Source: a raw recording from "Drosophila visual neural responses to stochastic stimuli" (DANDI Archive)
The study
The authors alter ion channel expression, or block synaptic output, in single cell types of the fly motion-detection circuit, and image the direction-selective neurons T4 (light edges) and T5 (dark edges) to ask how input timing relates to the speed tuning of motion detection.

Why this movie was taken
It is one of many recordings, collected to compare manipulated flies with controls. By its label (T4T5_GC6f_Slo), this living female carries the slo (slowpoke potassium channel) overexpression transgene with no target cell type, so it is a genetic control. T4 and T5 express GCaMP6f (brighter when calcium rises), imaged by two-photon in the optic lobe. Left: fluorescence. Right: dF/F against each pixel's 25th percentile in the clip, -37.7% (black) to +527.0% (white). The clip covers the first 59.69 s (raw frames 1-780 of 12762), 4 averaged per frame, about 0.31 s each, assuming 13 Hz (the series header says 3 Hz). Visual stimuli were used in the session, but their content and timing here are not stored. Scale and orientation are unknown. Stored frames appear already motion-corrected, so black margins or jumps can occur; stripes or uniform flicker are probably stray stimulus light. Averaging and smoothing hide fast or fine changes. No structures are labelled.

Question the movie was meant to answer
Does calcium fluorescence in the T4/T5 neurons of this control fly change during the clip, and if so where and when?

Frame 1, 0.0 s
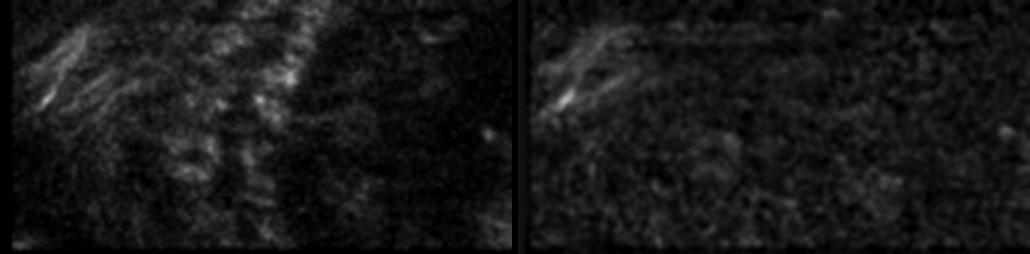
T4 and T5 are the fly's first strongly direction-selective motion neurons. From other work, T4 dendrites collect light-edge signals in medulla layer M10 and T5 dendrites collect dark-edge signals in lobula layer 1. Each compares inputs that arrive with different delays from neighbouring points in visual space, then sends its axon to one of four lobula plate layers, one per preferred direction. Depolarisation opens voltage-gated calcium channels, and GCaMP6f reports the resulting calcium rise. Slowpoke is a calcium-activated potassium channel that helps repolarise membranes, so overexpressing it in an input neuron could alter that input's timing. With no cell type targeted here, the transgene should be silent and the circuit's timing close to normal.

At this moment most of the T4/T5 population sits near its resting calcium level, with dF/F low and grainy across the field. Expression outlines a bundle of slender parallel neurites, a patchy band of neuropil, probably terminals or dendrites, and ring-like profiles that may be cell bodies; none can be assigned with confidence. The bundle is the exception: several neurites, one especially, already stand above their own baseline. That suggests locally raised calcium, though a small tissue shift across such thin processes could look similar, and no stimulus can be linked to it.

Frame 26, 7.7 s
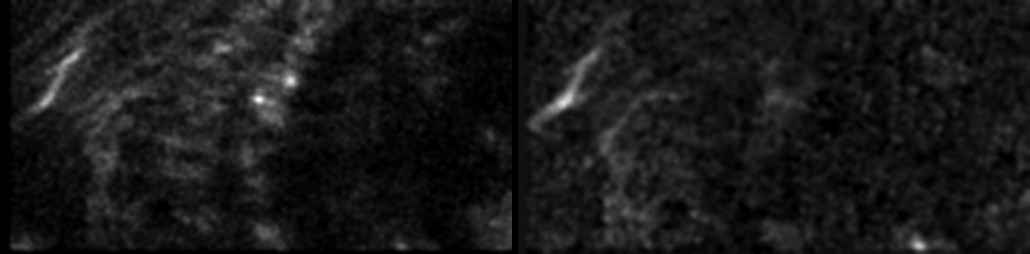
A few T4/T5 neurites complete one calcium episode and start another. In the bundle, the neurite already raised at the start climbs to about 500% dF/F by 0.3 s, stays between about 400 and 500% until 1.5 s, halves by 1.8 s and is close to baseline by 3.7 s. Two smaller events follow: a short process beside the bundle's inner side flashes at 3.1 s, and the bundle neurite rises again to about 200% at 5.5-5.8 s. The bundle is then quiet from 6.5 to 7.1 s. From 7.4 s a long, kinked stretch of neurite there brightens, and by 7.7 s a second process lights up along its curved course into a faint patch of neuropil. Two puncta in the patchy band are also bright at 1.2 and 7.7 s, though their dF/F change is small.

The plateau, gradual decay and partial return along whole processes favour repeated calcium entry followed by buffering and extrusion, making the tissue shift I raised earlier a less complete explanation, though slight focus changes may contribute. Most other neurites stay quiet, as expected if only cells whose receptive field and preferred direction match the input depolarise. That a moving stimulus drove this is a guess.

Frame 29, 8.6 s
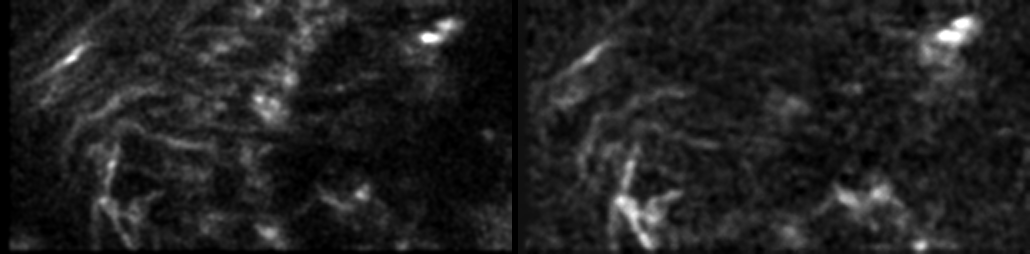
T4/T5 activity now spreads from a few neurites to several separate groups, recruited one after another. By 8.0 s calcium rises in a branching neurite and its side branches, where only faint neuropil signal was present before, and it stays high through 8.6 s. A diffuse rise in the previously dim neuropil across the field at 8.0 s gives way to two compact, very bright patches by 8.3 s. A third group, faint at 8.3 s, is clear at 8.6 s.

In the bundle, the kinked stretch fades while a straight segment stays bright, probably a different neurite with its own time course. Curved neurites nearby brighten too.

The compact patches may be terminals or dendrites, where calcium channels and synapses concentrate. Staggered onsets would fit an edge sweeping across neighbouring receptive fields. In another control fly's recording, responses travel along one neuropil band at almost the same time, about 7.7 to 8.9 s, so a moving stimulus common to the sessions is probable, though its content is not stored. The dimmest tissue also brightens slightly from about 8 s, probably stray screen light. Because the two puncta in the patchy band change little, whole-field movement is an unlikely sole cause, though local focus shifts could exaggerate the thin processes.

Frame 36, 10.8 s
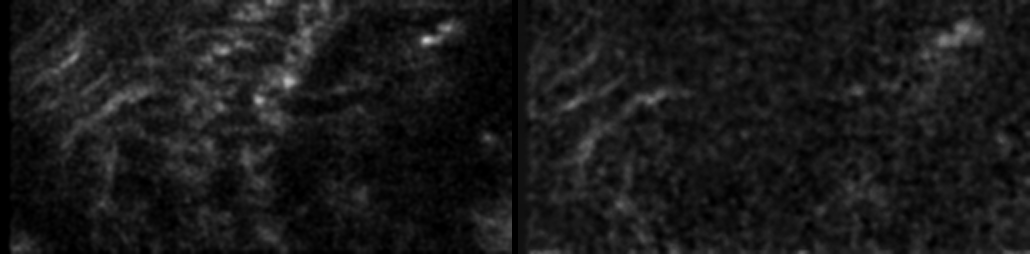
Calcium falls back toward rest in most of the T4/T5 processes recruited earlier, but on different schedules, so this looks like several cells ending separate episodes. The straight bundle segment fades after 9.2 s, and by 10.8 s a neighbouring parallel neurite stands modestly above baseline. The long curved neurite, faint at 8.6 s, is strongest around 10.2 s and still visible at 10.8 s. The branching neurite dims unevenly and is almost gone by the end. Both compact patches dip near 8.9-9.2 s and recover by 10.2 s; then one disappears and the other weakens.

Declining input probably lets calcium channels close while pumps and buffers clear the cytosol. GCaMP6f is fast enough to follow much of the final fall. However, the branches change shape between frames, and separate groups drop together as the band's puncta sharpen at 10.8 s, so focus shifts may matter more than I allowed earlier. The shared dip and recovery could be renewed input or movement.

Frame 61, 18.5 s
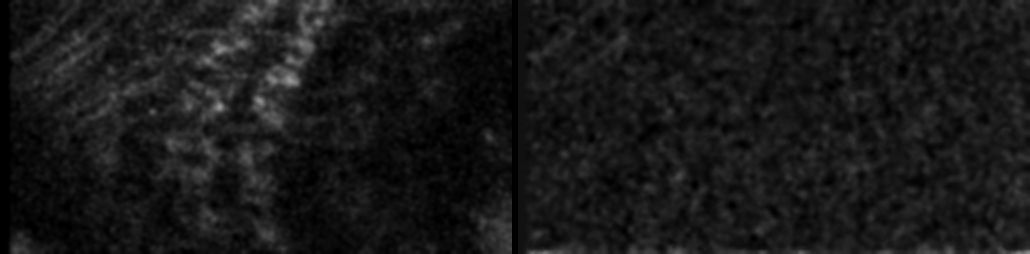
The T4/T5 population settles to rest, apart from activity largely confined to the parallel bundle. The long curved neurite and the remaining compact patch are only faint by 12.0 s and at baseline by about 13 s. In the bundle, the straight segment flares again, doubling from about 100 to 200% dF/F between 11.1 and 11.7 s, then falls to baseline by 12.9 s. From 13.2 s the signal lies farther along the bundle, either in the same neurite or in a neighbour, and stays raised but uneven, strongest at 14.2-15.4 s, low at 16.3 s and partly recovered at 16.6-17.2 s. A curved process outside the bundle shows weakly at 16.9 s only. By 18.5 s the bundle signal has almost gone.

Several seconds of raised signal with partial recoveries outlasts GCaMP6f's usual decay, so repeated calcium entry is more likely than one slowly cleared transient. Small focus shifts across so thin a process could mimic some of these swings. The bundle and band remain visible at 18.5 s, so the quiet is probably real rather than a loss of the imaging plane. Weakened input or absent preferred motion could explain it, but the stimulus is unknown.

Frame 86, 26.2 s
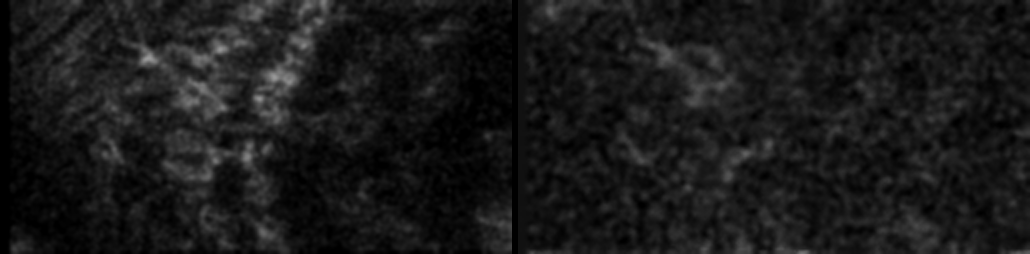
The T4/T5 population stays at rest for several seconds, then small groups rise modestly in new places. From 18.5 to 22.2 s no process stands clearly above baseline, so the lull is sustained. A small patch among the ring-like profiles beside the band then brightens twice: it peaks at 24.0 s, drops by more than half at 24.3 s, and returns more strongly at 25.2-25.5 s, to about 300% dF/F, as a bent strand that has mostly faded by 26.2 s. From 24.0 s a slender process running across the bundle's direction toward the patchy band is raised, joined by short fragments nearby. By 26.2 s the signal near that process's inner end forms a loop-like, branched outline.

Renewed input to a few cells could open calcium channels in these neurites, and two peaks about 1.2 s apart in one place, while the crossing process stays raised, suggest that the patch has its own input. However, the parallel bundle becomes less distinct by 26.2 s as the crossing process and rings sharpen in the fluorescence itself. A focus shift bringing different neurites into the plane is therefore also likely for the crossing process, perhaps combined with real calcium entry. No stimulus can be linked to either.

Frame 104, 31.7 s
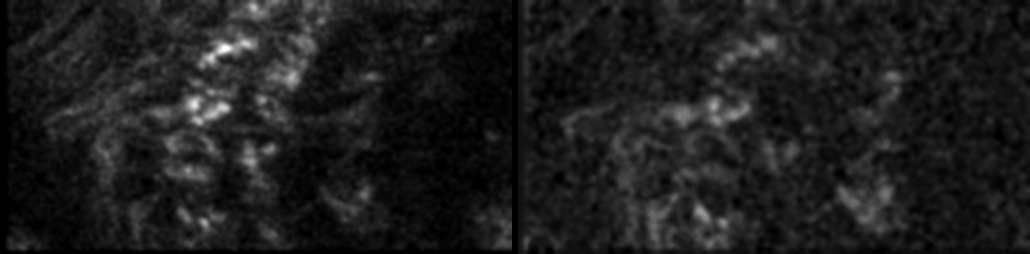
T4/T5 activity moves from brief, isolated events to a broader recruitment that reaches the patchy neuropil band. The loop-like outline fades by 28.0 s. A bundle neurite brightens at 26.8-27.4 s and has largely dimmed by 28.0 s, when part of one ring-like profile flares; by 28.3 s a faint patch rises in the dim neuropil beyond the band. The band's end at the field edge brightens from 28.6 s and is strong from 29.2 to 30.8 s. By 31.7 s most of that signal is gone, and a beaded curved segment farther along the band and a compact cluster are bright, the cluster joined to a process reaching toward the bundle.

The beads may be synaptic varicosities with calcium entering through voltage-gated channels, and the handover between sites would fit different cells being driven in turn, though the stimulus is unknown. The tissue makes its largest sideways movement so far at about 29-30.5 s, so the edge signal could partly be movement. The rings, nearby strands and distant neuropil also rise together at 31.7 s as the bundle weakens, so a focus shift may contribute there too. The bright band segments stand out in raw fluorescence while neighbouring puncta change less, which favours some real calcium rise there.

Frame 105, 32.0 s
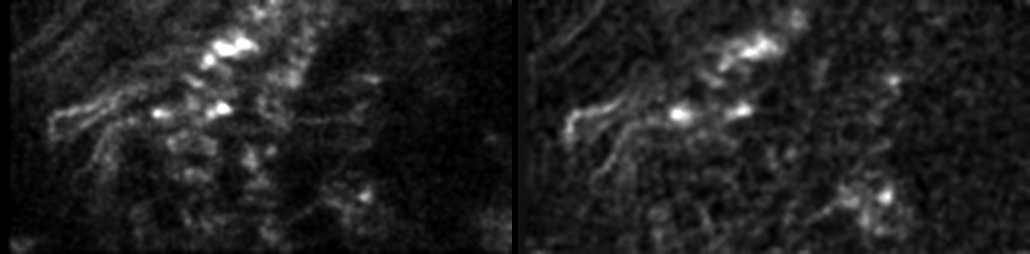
T4/T5 calcium climbs sharply at a few sites along the patchy band within about 0.3 s, the strongest rise there so far. The faint beads of the curved segment become a much brighter, nearly continuous strand. The compact cluster, by contrast, resolves into two intense spots with a dimmer gap between them. Meanwhile the kinked neurite at the bundle's edge and a thinner branch below it brighten along their length, and the distant neuropil patch concentrates into a bright spot with fine branches.

Near-simultaneous recruitment of separate sites suggests several cells receiving strong input together, opening calcium channels in probable varicosities. A shared stimulus is likely: in another control fly's recording, responses begin to travel along one band at about the same moment, 31.4-32.0 s, about 24 s after a similar sweep there near 8 s. The stimulus itself is not stored. The rings and nearby strands fade over the same step, and the cluster changes shape as well as brightness, so the tissue may also have shifted in focus. The band spots are bright in raw fluorescence while neighbouring puncta are not, which favours real calcium entry there, but its size is uncertain.

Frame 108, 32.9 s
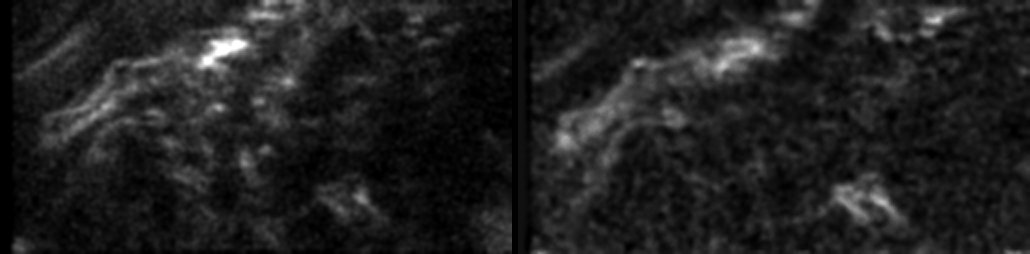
T4/T5 calcium shifts from two compact sites toward the neurites of the bundle, while the brightest band segment stays active. The two intense spots hold through 32.3 s, drop sharply by 32.6 s and are faint by 32.9 s. Over the same steps the kinked neurite and its parallel neighbours rise, clearest at 32.6 s, then blur into a broader, weaker glow. The thinner branch now runs up to one fading spot, so the two probably belong to the same cell.

The spots' fall is within GCaMP6f's range once calcium entry stops and pumps and buffers take over. The later neurite rise could be depolarisation opening channels along the processes, or other cells being driven in turn. But the rings fade and the bundle sharpens in the fluorescence itself, so a focus shift probably contributes to both. The band segment's persistence in raw fluorescence favours sustained calcium entry there.

Farther out, the distant neuropil spot becomes two branched strands, and a new group of fine fragments brightens at the field edge by 32.9 s, perhaps newly recruited cells or neurites entering the plane.

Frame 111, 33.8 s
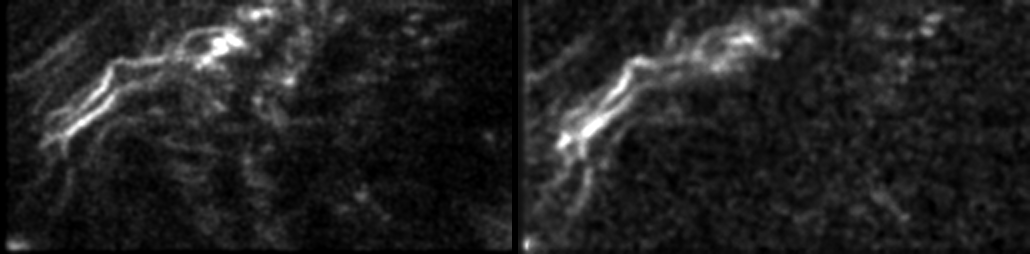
T4/T5 calcium now rises strongly along the bundle, and the neurites there do not all rise together. The lower of two parallel neurites leads, brightest near its outer end by 33.2 s and stronger still at 33.5 s. The kinked neurite catches up mainly between 33.5 and 33.8 s, and fine branches beyond the bundle's outer end also rise. Different timing in adjacent processes suggests separate cells, each depolarised by its own input and opening its own calcium channels.

The step to 33.2 s also sharpens the bundle and streaks the quiet neuropil, so movement contributes there; the broad glow at 32.9 s was probably partly defocus. Afterwards the neurites keep their outlines while brightening, and fainter parallel neurites alongside change little, which favours real calcium entry.

The band segment stays active. The distant branched strands fade by 33.5 s and the edge fragments weaken by 33.8 s, probably through calcium clearance, a focus change or both.

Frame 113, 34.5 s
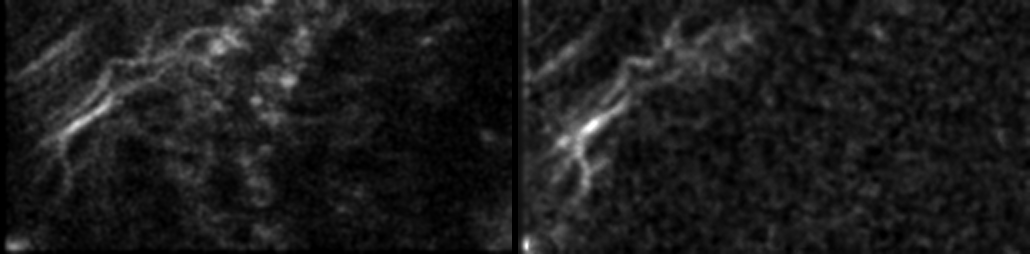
T4/T5 calcium falls through most of the recruited group while one neurite stays active, so these cells are ending their responses on different schedules. The kinked neurite and the bright band segment at its inner end dim together, partway by 34.2 s and strongly by 34.5 s. In fluorescence they look continuous, so they may be an axon or neurite and terminal of one cell, though overlapping cells could look the same. The lower parallel neurite weakens far less, and a branch at its outer end stays bright, perhaps because that cell still receives input. The bright spot at the kinked neurite's outer end lasts through 34.2 s, then fades.

A fall over about 0.6 s fits calcium entry stopping and clearance taking over. The distant spots and strand also vanish by 34.2 s, while the quiet parallel neurites rise slightly and the band's puncta become rounder. A focus shift therefore probably exaggerates the decline, but the lower neurite's persistence argues against it being the whole cause.

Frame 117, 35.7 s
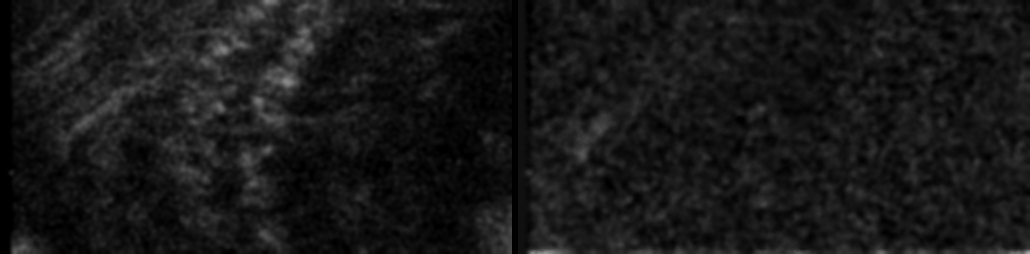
The last strongly active T4/T5 neurite returns close to its resting calcium level, ending the episode that began around 31.7 s. The lower parallel neurite loses its brightest spot by 34.8 s, holds a weaker signal through 35.1 s, dims further by 35.4 s and is only a faint trace at 35.7 s. Its outer branch stays clear at 34.8 s but fades ahead of the shaft. At 35.4 s the shaft curves smoothly into the branch's base, so the two probably belong to one cell. The kinked neurite and the glow at its inner end also disappear, mostly by 35.1 s.

This decline of about a second fits dwindling depolarisation, with calcium channels closing while pumps and buffers clear the cytosol. The fine branch may clear faster because of its larger surface-to-volume ratio, but it could also be leaving focus. The bundle blurs at 35.7 s, which may exaggerate the last drop. Still, the shaft and the band's puncta remain visible in fluorescence, so loss of the imaging plane is unlikely to explain the whole decline.

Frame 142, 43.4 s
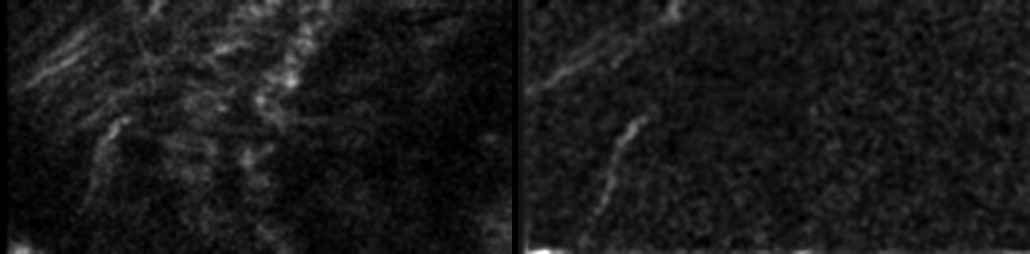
T4/T5 activity restarts as brief responses in a few processes, while the patchy band and distant neuropil stay near rest. The lower bundle shaft is still faint at 36.9 s. From 37.5 s a process crossing toward the bundle is raised, strongest at 38.5 s, with a bright spot at its inner end, possibly a branch point or varicosity. It nearly returns to baseline at 39.4-39.7 s as a bundle segment farther out rises, then both are bright together at 40.0-40.3 s and faint at 40.9 s; the crossing process brightens once more at 41.5 s. By 42.2 s, a long, bent neurite beside the bundle's inner side is strongly raised along its length; by 43.4 s it has dimmed, while a bundle neurite, raised since 42.2 s, is active over a longer stretch.

The scattered, staggered onsets suggest that separate cells are each receiving enough input to open calcium channels, with no known stimulus link. The crossing process pulses three times along one steady course in fluorescence, which favours repeated calcium entry and clearance, though shared brightening at 40.0-40.3 s could partly be movement. The bent neurite was barely visible at 40.9 s, so a focus shift may add to its rise, but the band's steady puncta argue against a large whole-field shift.

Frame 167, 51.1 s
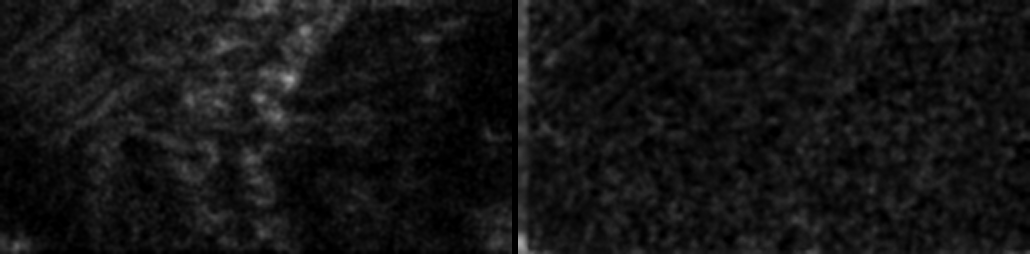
The T4/T5 population finishes its brief responses and returns to rest, with the bundle the last to quieten. The bent neurite loses nearly all its signal by 44.6 s, and only a faint trace of its course remains in fluorescence. In the bundle, a short segment nearer the band peaks at about 44.6 s as the bent neurite falls and stays well raised until about 46.2 s, while a neighbouring neurite is raised throughout and strongest toward its outer end at 45.5 s. Both are back near baseline by 47.1-47.4 s. The band's puncta rise slightly at 45.8 s, too little to separate from a focus change.

The different peak times suggest that these processes follow separate inputs but lose them at nearly the same time, with pumps and buffers then clearing calcium. From 47.4 to 48.6 s, weak alternating streaks appear along many parallel neurites at once, which indicates tissue displacement rather than shared calcium entry. The fall was already complete by then, and the band and fainter bundle neurites remain visible through 51.1 s, so the lull is probably largely real.

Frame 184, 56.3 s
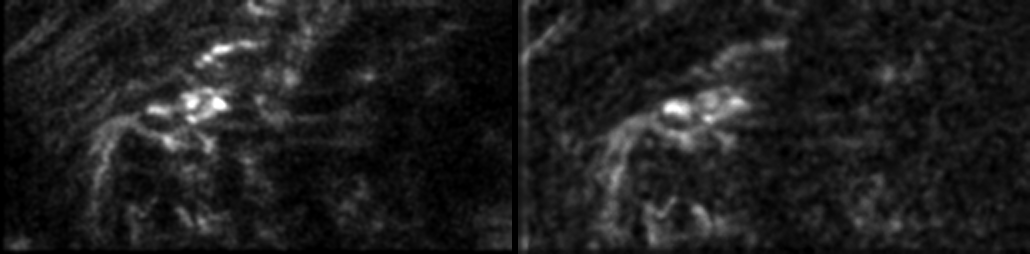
The T4/T5 population stays near rest until 55.4 s, then a large group of processes rises together within about 0.9 s. Two small events interrupt the lull. A short strand at the band's edge of the field, a site that also brightened before the 32 s episode, is raised to about 200% from 52.6 to 55.4 s and back near baseline by 56.3 s; it could be one cell's sustained calcium or a small displacement. The distant neuropil patch flickers weakly at 52.6 s and again at 55.1 s.

Two looped fragments lead from 55.7 s and peak at 56.0 s. By 56.3 s, a process bending around the bundle's inner side is raised along its length and runs into compact, intense spots and short branches. A beaded strand and, faintly, the distant neuropil also rise. The spots and strand lie where activity began about 24 s earlier, so the same cells are probably being driven again, opening calcium channels most densely in the probable varicosities. A repeated stimulus is a likely cause, though none is recorded.

The band's puncta dim as the bundle's neurites sharpen, so a focus shift may contribute. The spots' very bright fluorescence favours added calcium entry, but its size is uncertain.

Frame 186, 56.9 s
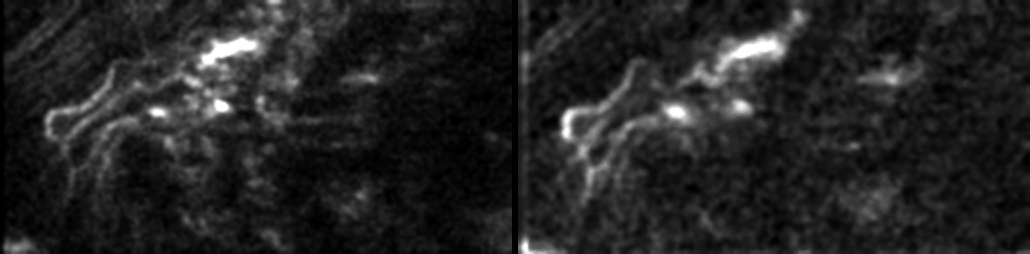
T4/T5 calcium surges in the beaded strand while part of the group recruited just before it is already fading, so these processes follow different time courses. The strand strengthens modestly by 56.6 s, then steeply by 56.9 s, filling into a nearly continuous, intense segment. It kept its position and outline in fluorescence throughout, which favours strong calcium entry, probably through voltage-gated channels in a terminal or dendrite.

Two compact spots stay bright while the loops and short branches around them fade, so the group probably contains several overlapping cells. The distant neuropil spot also grows into a short strand.

A hairpin-shaped neurite, faint at 56.6 s, is bright by 56.9 s. Its long limb follows the course of the kinked neurite active at 32-35 s, so it is very probably the same process, and the whole pattern closely repeats the one seen about 24.6 s earlier. Such a match favours the same cells being driven again by similar input, with no stimulus record to confirm it. A thin process from the strand runs toward the hairpin's base, so the two may belong to one cell. The bending process sharpens into thin neurites as the looped fragments disappear, so a focus shift may exaggerate the hairpin's rise.

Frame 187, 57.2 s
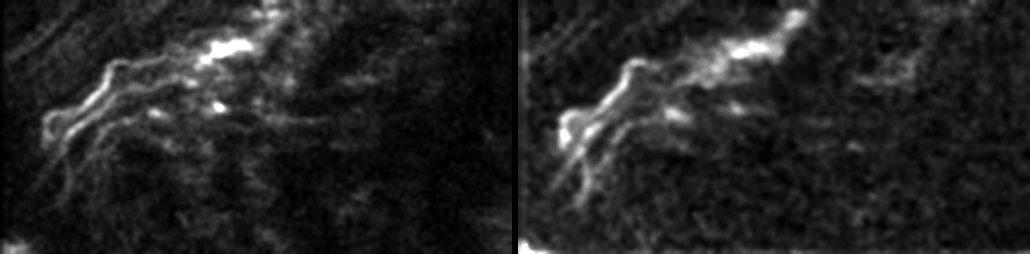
T4/T5 calcium now climbs along the hairpin neurite and its inner neighbour, while the compact spots decline. At 56.9 s the hairpin's signal was strongest at its outer bend. By 57.2 s its long limb is nearly as bright, and in fluorescence it continues through a kink toward the beaded strand, so this limb is a more likely link to the strand than the process I noted at its base. If they are one cell, depolarisation could be opening calcium channels along a neurite and its terminal or dendrite. Voltage would spread far faster than this, so the lag more likely reflects local calcium build-up.

The strand stays intense, and its signal reaches farther toward the field edge, consistent with sustained entry. The two spots weaken, probably as clearance overtakes entry, and the distant strand becomes diffuse.

The bend changes shape and the band's puncta blur, so a focus shift contributes, but the limb brightening along its previous course favours a real calcium rise.

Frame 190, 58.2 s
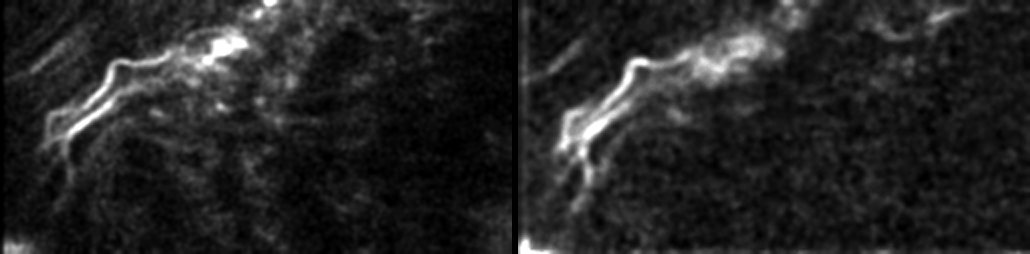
T4/T5 calcium keeps building in the neurites as it falls in the beaded strand, so the two parts peak at different times. The hairpin's long limb strengthens mainly by 57.5 s and then holds. Its inner neighbour, bright only near its outer end at 57.2 s, fills progressively inward through 57.8 s and stays high. Both keep their course in fluorescence, which favours sustained calcium entry over a focus shift.

The limb's signal now runs past the kink almost to the strand, strengthening the case for one cell, though overlapping cells remain possible. The strand drops from its peak to a patchier, moderate signal, and its extension toward the field edge fades after 57.8 s. Terminals or dendrites could load and clear calcium faster than the neurite shaft, but that is a guess.

The compact spots and the process bending around the bundle's inner side keep fading, probably through clearance. The distant strand gives way to thin curved fragments elsewhere, so newly driven cells or a slight focus change are equally plausible there.

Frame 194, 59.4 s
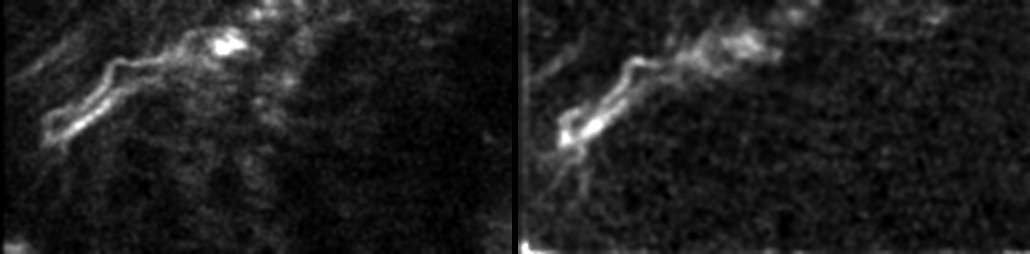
T4/T5 calcium now begins to fall in most of the recruited group, but unevenly, and the clip ends before these cells return to rest. The hairpin's long limb dims gradually from 58.5 s, while its inner neighbour stays bright near its outer end at 59.4 s. The beaded strand loses signal mainly in the part nearer the bundle, as a compact portion farther along stays raised. Calcium entry has probably weakened enough for pumps and buffers to gain, with input or local channel activity lasting longer at the bright sites.

The fine branch beyond the hairpin's outer end fades by 59.1 s, ahead of the shafts, as the outer branch did near 35 s. Fast clearance in a thin process could explain this, but a faint trace returns at 59.4 s and the separate straight neurites brighten and dim meanwhile, so focus shifts contribute. The limb and inner neighbour keep their outlines in fluorescence, favouring a partly real decline. The distant curved fragments also fade, mostly by 58.8 s.

